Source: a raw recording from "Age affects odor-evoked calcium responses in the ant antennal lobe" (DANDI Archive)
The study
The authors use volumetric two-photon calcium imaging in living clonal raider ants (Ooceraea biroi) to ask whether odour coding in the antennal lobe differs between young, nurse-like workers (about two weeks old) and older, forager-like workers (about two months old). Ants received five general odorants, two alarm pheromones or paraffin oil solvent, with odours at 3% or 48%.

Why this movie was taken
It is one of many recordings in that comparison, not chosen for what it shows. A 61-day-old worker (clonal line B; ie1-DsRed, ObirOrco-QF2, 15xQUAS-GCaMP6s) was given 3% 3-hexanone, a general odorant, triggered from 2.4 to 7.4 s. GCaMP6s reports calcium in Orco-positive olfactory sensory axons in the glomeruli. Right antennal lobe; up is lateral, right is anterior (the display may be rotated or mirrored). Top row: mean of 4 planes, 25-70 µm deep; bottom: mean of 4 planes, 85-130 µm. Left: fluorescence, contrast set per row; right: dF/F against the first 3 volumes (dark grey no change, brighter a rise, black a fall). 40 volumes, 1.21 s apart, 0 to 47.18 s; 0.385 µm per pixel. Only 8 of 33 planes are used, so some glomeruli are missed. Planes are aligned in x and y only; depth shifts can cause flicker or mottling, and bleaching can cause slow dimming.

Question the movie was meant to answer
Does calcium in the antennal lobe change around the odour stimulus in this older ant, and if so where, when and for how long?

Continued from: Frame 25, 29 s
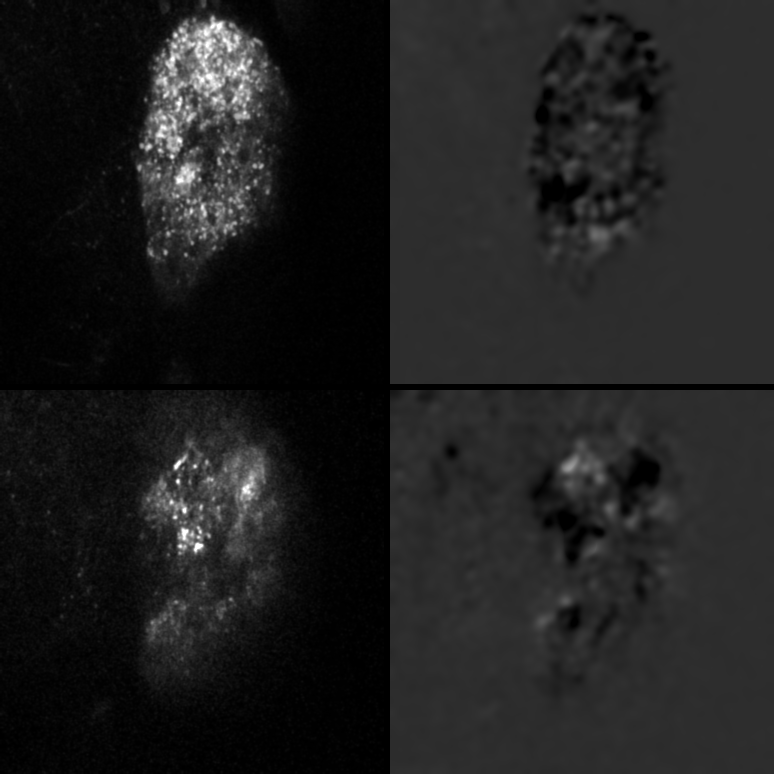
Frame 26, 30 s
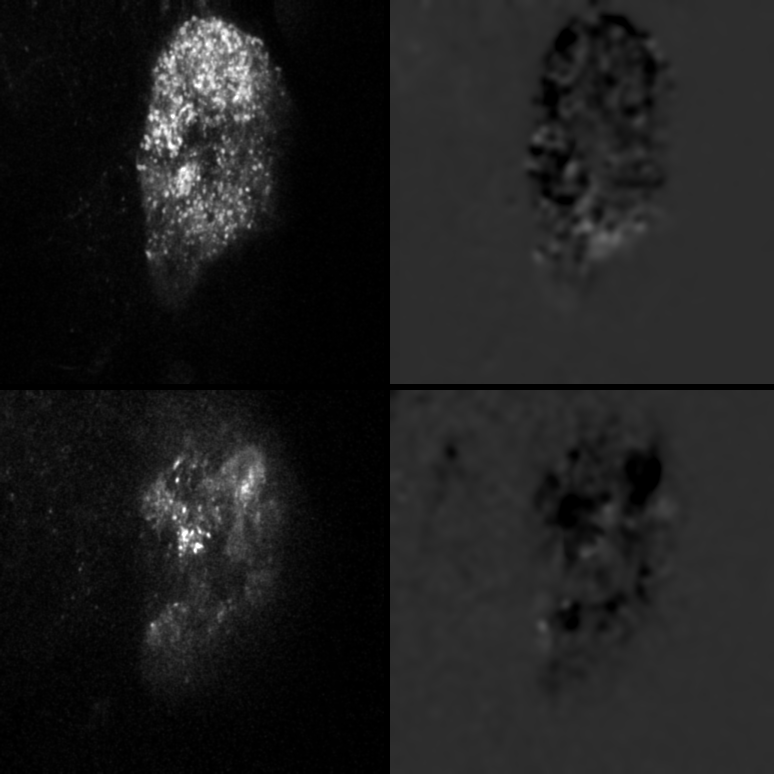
The responding sensory neuron class shows no new calcium entry about 23 s after the odour command ended. Its anterior deep glomerulus keeps only a faint excess, no stronger than at 29 s, while the tissue around it changes much more.

The deep lateral axons lose their whole rise within one volume and end near or slightly below baseline, with their coarse processes dimming in the fluorescence. GCaMP6s rarely clears that fast, so another depth shift is the likelier cause. The bright posterior-medial rims mostly fade at the same time, so the simple seesaw tilt I described at 29 s does not hold here; the motion is probably more complex. The bright anterior glomerulus darkens over a wider area as the lateral axons fall, further coupling its signal to movement.

The shallow medial patch becomes smoother and slightly broader while posterior grains darken and rearrange. Growth this late, during a shift, does not support a second odour response.

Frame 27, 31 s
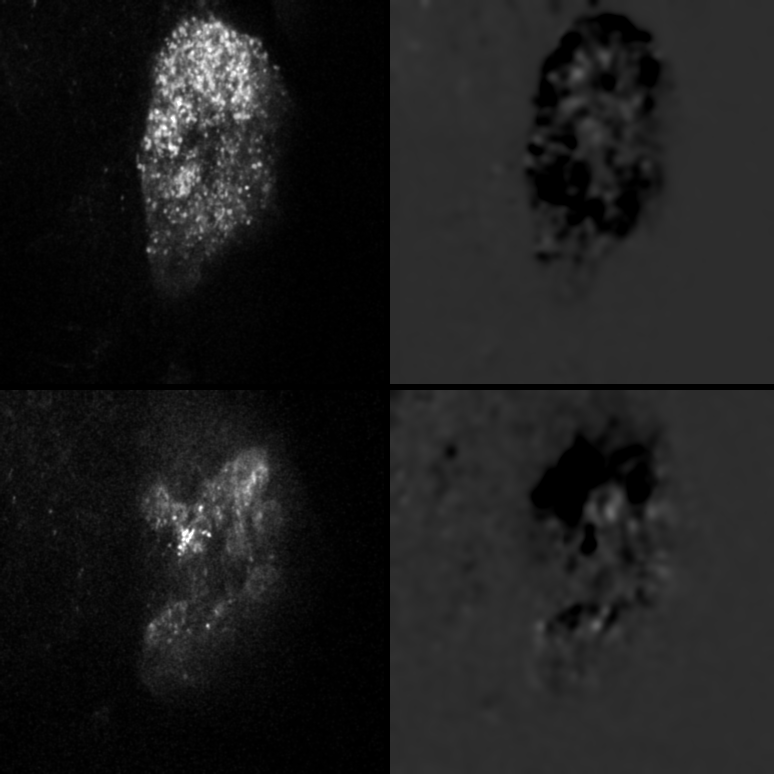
The brain probably makes one of its largest shifts so far, and the sensory axons show no convincing new calcium entry about 24 s after the odour command ended. The coarse deep lateral axons vanish from the sampled planes within one volume, leaving a broad, strongly dark area. At the same time the shallow lobe darkens around most of its margin while its interior brightens in patches, as if the planes now cut a slightly smaller section. Synchronised silencing of many sensory neuron classes would not explain the lost structures.

A ring-shaped rise posterior-medial to the bright anterior glomerulus, and the clearer outline of the tentative glomerulus further medially, fit neuropil entering the planes. The responding glomerulus keeps only a faint excess.

The shallow medial terminals lose their rise and turn largely dark as the lobe's edge recedes there. The persistence I used at 11 s to support a second input is therefore weaker evidence, because that patch lies along a margin sensitive to movement.

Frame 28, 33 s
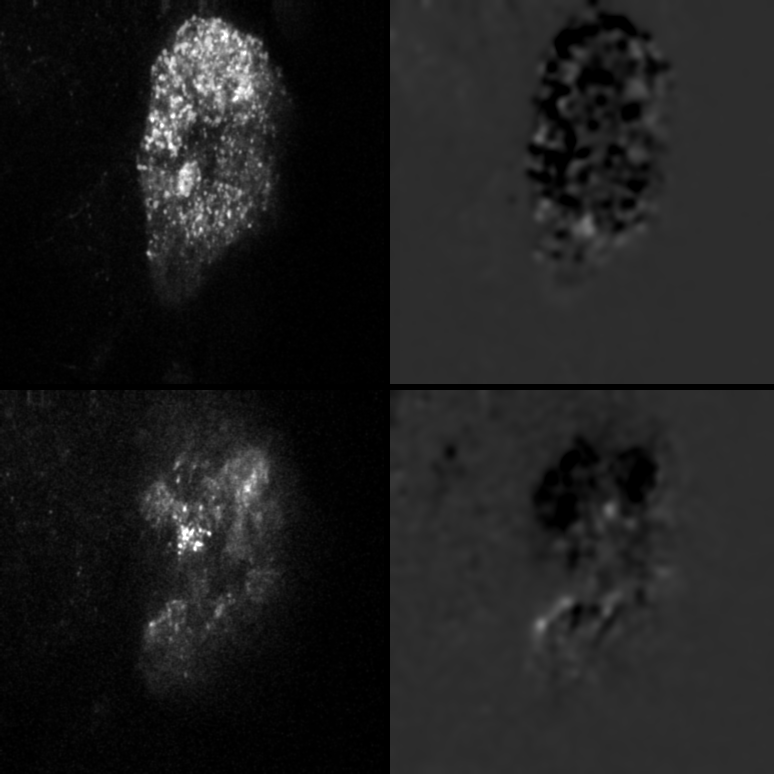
The brain is probably sliding part of the way back after its large shift, and the sensory axons show no convincing new firing about 25 s after the odour command ended. Coarse lateral axons partly reappear in the deep planes and the dark area there shrinks and breaks up. The posterior-medial neuropil gains a thin bright rim, as displaced axons would. The bright anterior glomerulus stays dark, so it has not followed this partial return.

The ring posterior-medial to that glomerulus collapses to a small spot within one volume, which supports tissue passing through the planes over calcium entry into one receptor class. The responding glomerulus is now hard to separate from its surroundings.

In the shallow lobe, the medial darkness breaks up and a small rise returns there, while the patchy interior rise turns to dark mottling. Opposite changes in neighbouring neuropil suit rearranged terminals, and this returning medial spot does not strengthen the case for a second odour input.

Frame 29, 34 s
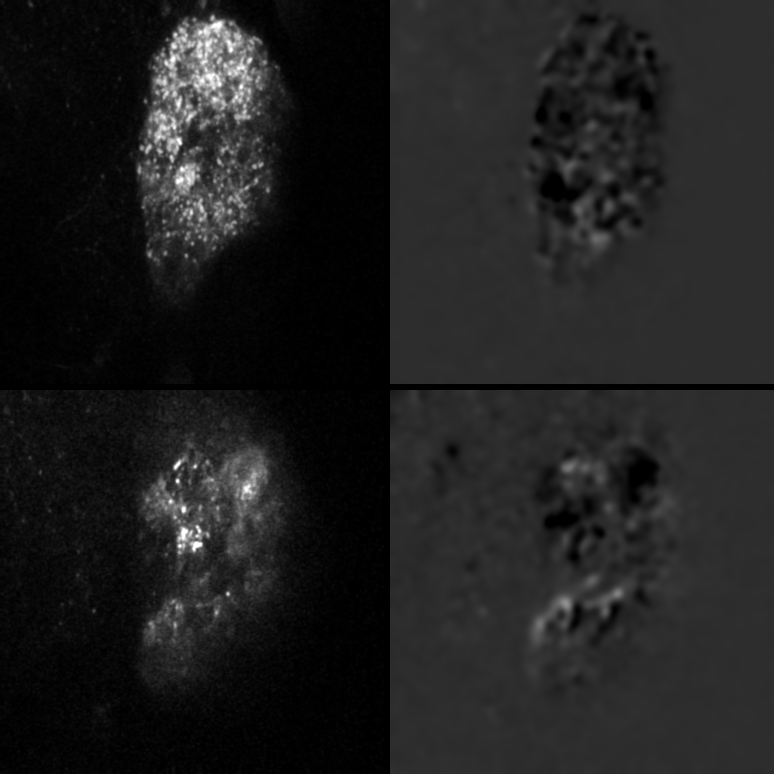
The sensory axons show no convincing new calcium entry about 27 s after the odour command ended; the brain is probably completing the return that began at 33 s. Deep lateral axons go from strongly dark to mildly bright within one volume as their coarse processes reappear, which suits tissue re-entering the planes better than a burst of firing. The posterior-medial rim brightens at the same time, with dark grains woven through it, so both ends of the lobe rise together rather than tilting in opposition.

The bright anterior glomerulus stays dark despite this recovery, so its dimming does not simply track the lateral axons as I suggested at 30 s. It has lost about a fifth of its fluorescence, against under a tenth for the lobe on average. Uniform bleaching can explain only part of that; a lasting local offset could add to it, and reduced firing is not excluded.

The responding glomerulus remains near baseline. In the shallow lobe the dark lateral margin eases, but the dark patch just posterior to the bright cluster reopens as at 29 s, and the small medial rise moves toward the edge, as displaced terminals would.

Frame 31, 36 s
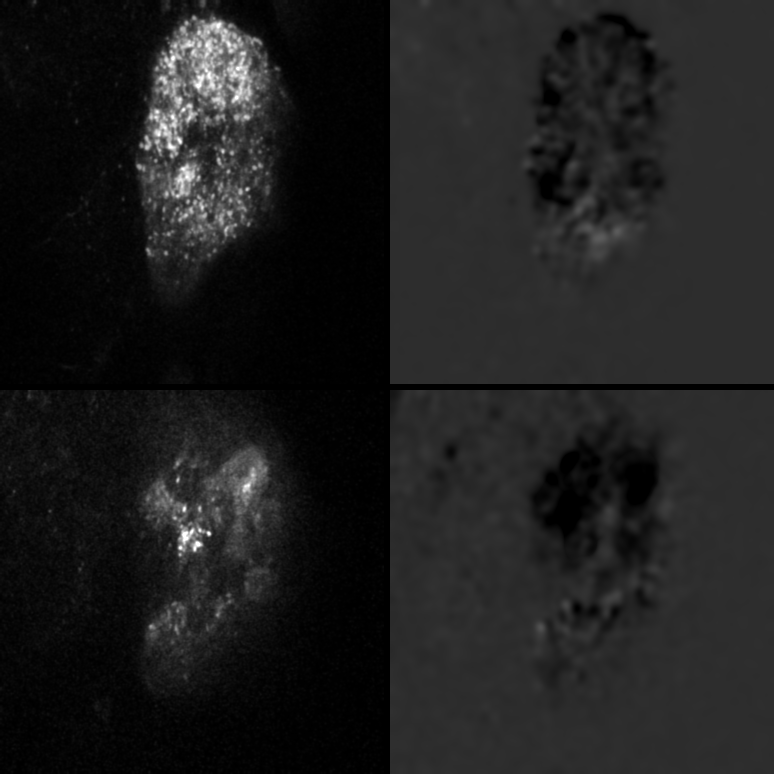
The brain is probably sliding out of the sampled depth again, and the sensory axons show no convincing odour-linked calcium entry about 29 s after the command ended. Deep lateral axons lose part of their rise at 35 s and turn strongly dark at 36 s as their coarse processes thin out. The posterior-medial rims persist at 35 s, then break into weak grains at 36 s, so the two ends of the lobe do not move in lockstep.

The bright anterior glomerulus changes from rounded to wedge-shaped yet keeps a bright core, so a different cut through it probably explains much of its deepening darkness. Neuropil just medial to it, where the responder lay, now dips slightly below baseline. Its earlier calcium excess is no longer detectable, but this shift prevents dating full clearance.

The shallow medial patch broadens while the lateral margin darkens, much as at 30 s. Its recurrence with lateral axon loss again favours movement over a second odour input.

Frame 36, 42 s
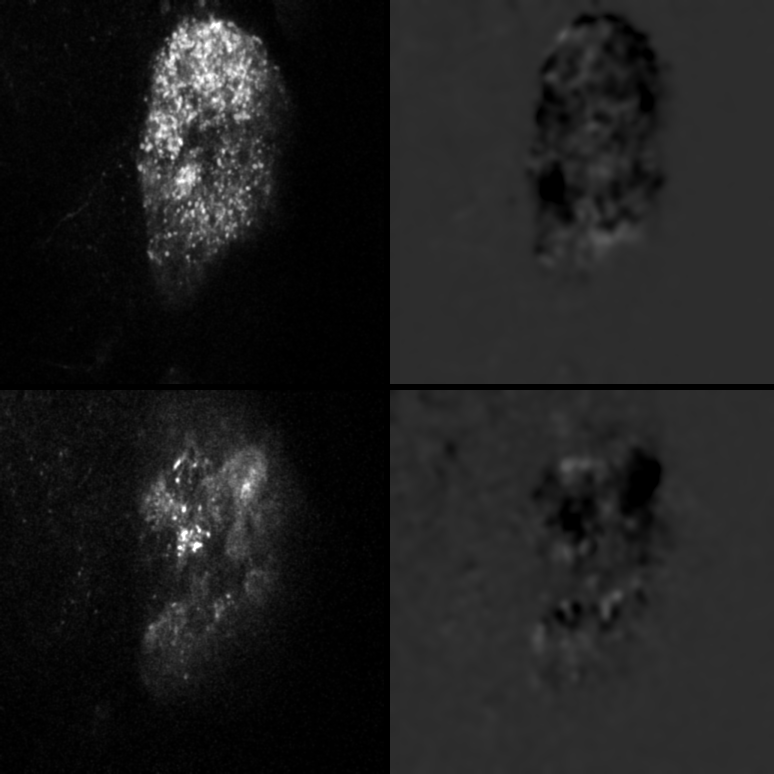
The sensory axons show no convincing new odour-driven calcium entry by 42 s, about 35 s after the command ended, and the brain is probably drifting back gradually. The deep lateral darkness shrinks to a core over several volumes, and a bright band appears along its lateral side as coarse axons sharpen again. Such a border between gain and loss suits displaced axons better than firing in one receptor class.

The bright anterior glomerulus regains a rounder outline but stays strongly dark, so the altered cut I favoured at 36 s cannot be the whole explanation. It has lost over a quarter of its fluorescence, more than twice the lobe's average loss, so uniform bleaching cannot be the whole explanation either; a lasting depth offset or lower resting calcium remains possible. Neuropil just medial to it dims along with the lobe to somewhat below baseline, so the responder shows no detectable return of calcium.

In the shallow lobe, mild darkening persists across much of the interior, to which bleaching may contribute. The medial patch nearly disappears by 39 s, then partly returns by 42 s, far too late to support a second odour input.

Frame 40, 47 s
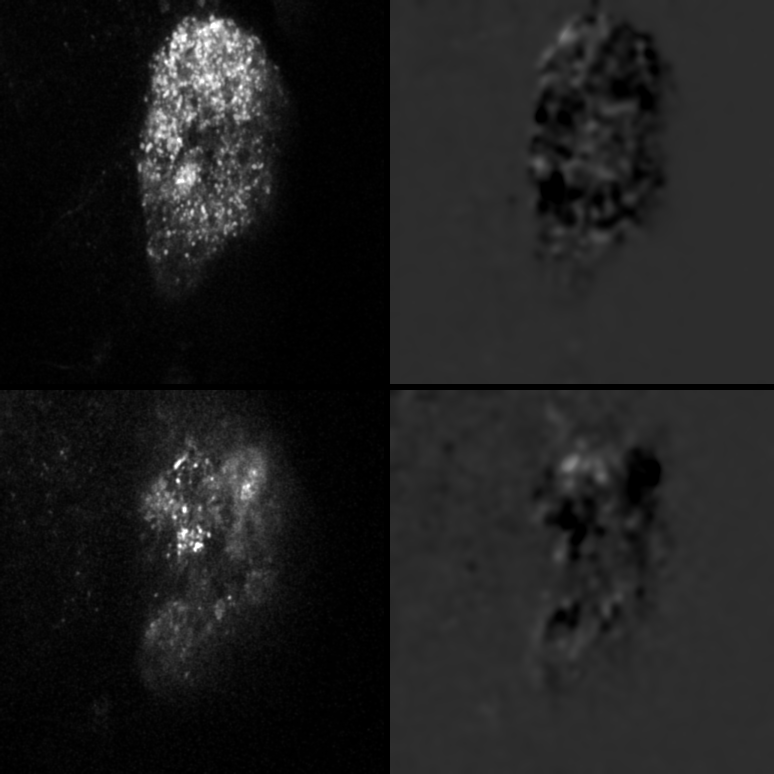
The sensory axons end the recording with no detectable odour-driven calcium, about 40 s after the command ended. The neuropil just medial to the bright anterior glomerulus, where the responder lay, stays modestly below baseline, about as much as the lobe as a whole.

The brain has probably settled at a new offset instead of continuing the return I described at 42 s. The band of deep lateral axons brightens by 45 s and stays raised at 47 s, yet the dark core beside it persists, and grains of light and dark deepen across the shallow lobe, as displaced terminals would. The bright anterior glomerulus remains dark in every recent volume, by more than uniform bleaching would give, so a local offset and lower resting calcium stay unresolved.

The shallow medial patch shrinks, returns at 45 s and breaks up again, so a second input there remains unproven. Overall, one deep anterior glomerulus very probably responded in this older ant. Its rise was clear about 2.4 s into the command, peaked at 8 to 10 s, had halved by about 16 to 18 s and was down to a third or less by 21 s.

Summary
In the ant antenna, sensory neurons carry Orco plus a tuned receptor. From other work, axons sharing a receptor converge on one glomerulus, so odour identity becomes a spatial pattern of terminal calcium. Here Orco-positive axons filled the shallow lobe densely and formed coarser deep processes, with no glomerulus-shaped rise before odour. At about 5 s, calcium rose in a compact deep anterior glomerulus about 10 µm across, just medial to its bright neighbour. Its fluorescence peaked 80-90% above baseline at 8-10 s, just after the command ended at 7.4 s. It was about a third lower at 12-13 s, halved by about 16-18 s and down to a third or less at 21 s. By 36-47 s no excess was detectable. Spiking driven by 3-hexanone probably opened terminal calcium channels, with lingering vapour or continued firing delaying clearance.

Deep lateral axons swung strongly from before odour until the end, as their processes left and re-entered view. The brain was probably moving in depth, so those swings, and much of the shallow mottling, are not reliable signs of firing.

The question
Yes, in one place clearly. One deep anterior glomerulus very probably responded to 3-hexanone in this older ant: absent at 0 s, filled and bright at 8 s, faint at 21 s, undetectable at 47 s. Its rise was clear about 2.4 s into the command and stayed at roughly half its peak or more for about 12 s; movement blurs the end. A second recording of the same ant with 3-hexanone shows the same glomerulus rising in the same volume, and one with paraffin oil alone shows only diffuse drift there. Two other 61-day-old ants also show one dominant deep anterior spot. Shallow medial terminals rose around 6-17 s, but they did not decline with the responder, the repeat lacks a comparable rise and the oil recording has one, so a second input there is unproven. Most sampled neuropil showed no convincing response. With eight planes and no young ant given this odour, these recordings cannot count responding glomeruli or show an effect of age.

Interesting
1. Calcium in the responding glomerulus outlasts the command by about 10 s at half its peak or more, and it lasts at least as long in the repeat and in the two other old ants. Lingering vapour, slow receptor shut-off or slow calcium clearance could explain this; in flies, olfactory receptor neuron axons can also show odour-specific calcium after the odour ends (PMC5960692). I am fairly sure of the persistence, unsure of its cause. Measuring vapour at the antenna, recording sensilla and varying pulse length would separate them.

2. The bright neighbouring glomerulus is about 20% dimmer from 10 s and 28% dimmer by 42 s, more than twice the lobe's average loss. Odour-evoked inhibition is unlikely, because it does not dim during or soon after odour in the repeat; a lasting depth offset with some bleaching fits better. Confidence is moderate. A calcium-insensitive marker in the same axons would test this.

3. A rounded glomerulus further medially along the anterior edge brightens at 8 s and again near 13 and 18 s, each time with depth shifts that blur the reading. In the repeat, the matching place stays clearly raised until about 22 s, with no sustained rise in oil. It is probably a second, weaker input; confidence is moderate. Trials at 3% and 48%, using all planes with three-dimensional alignment, should show whether it scales with dose.

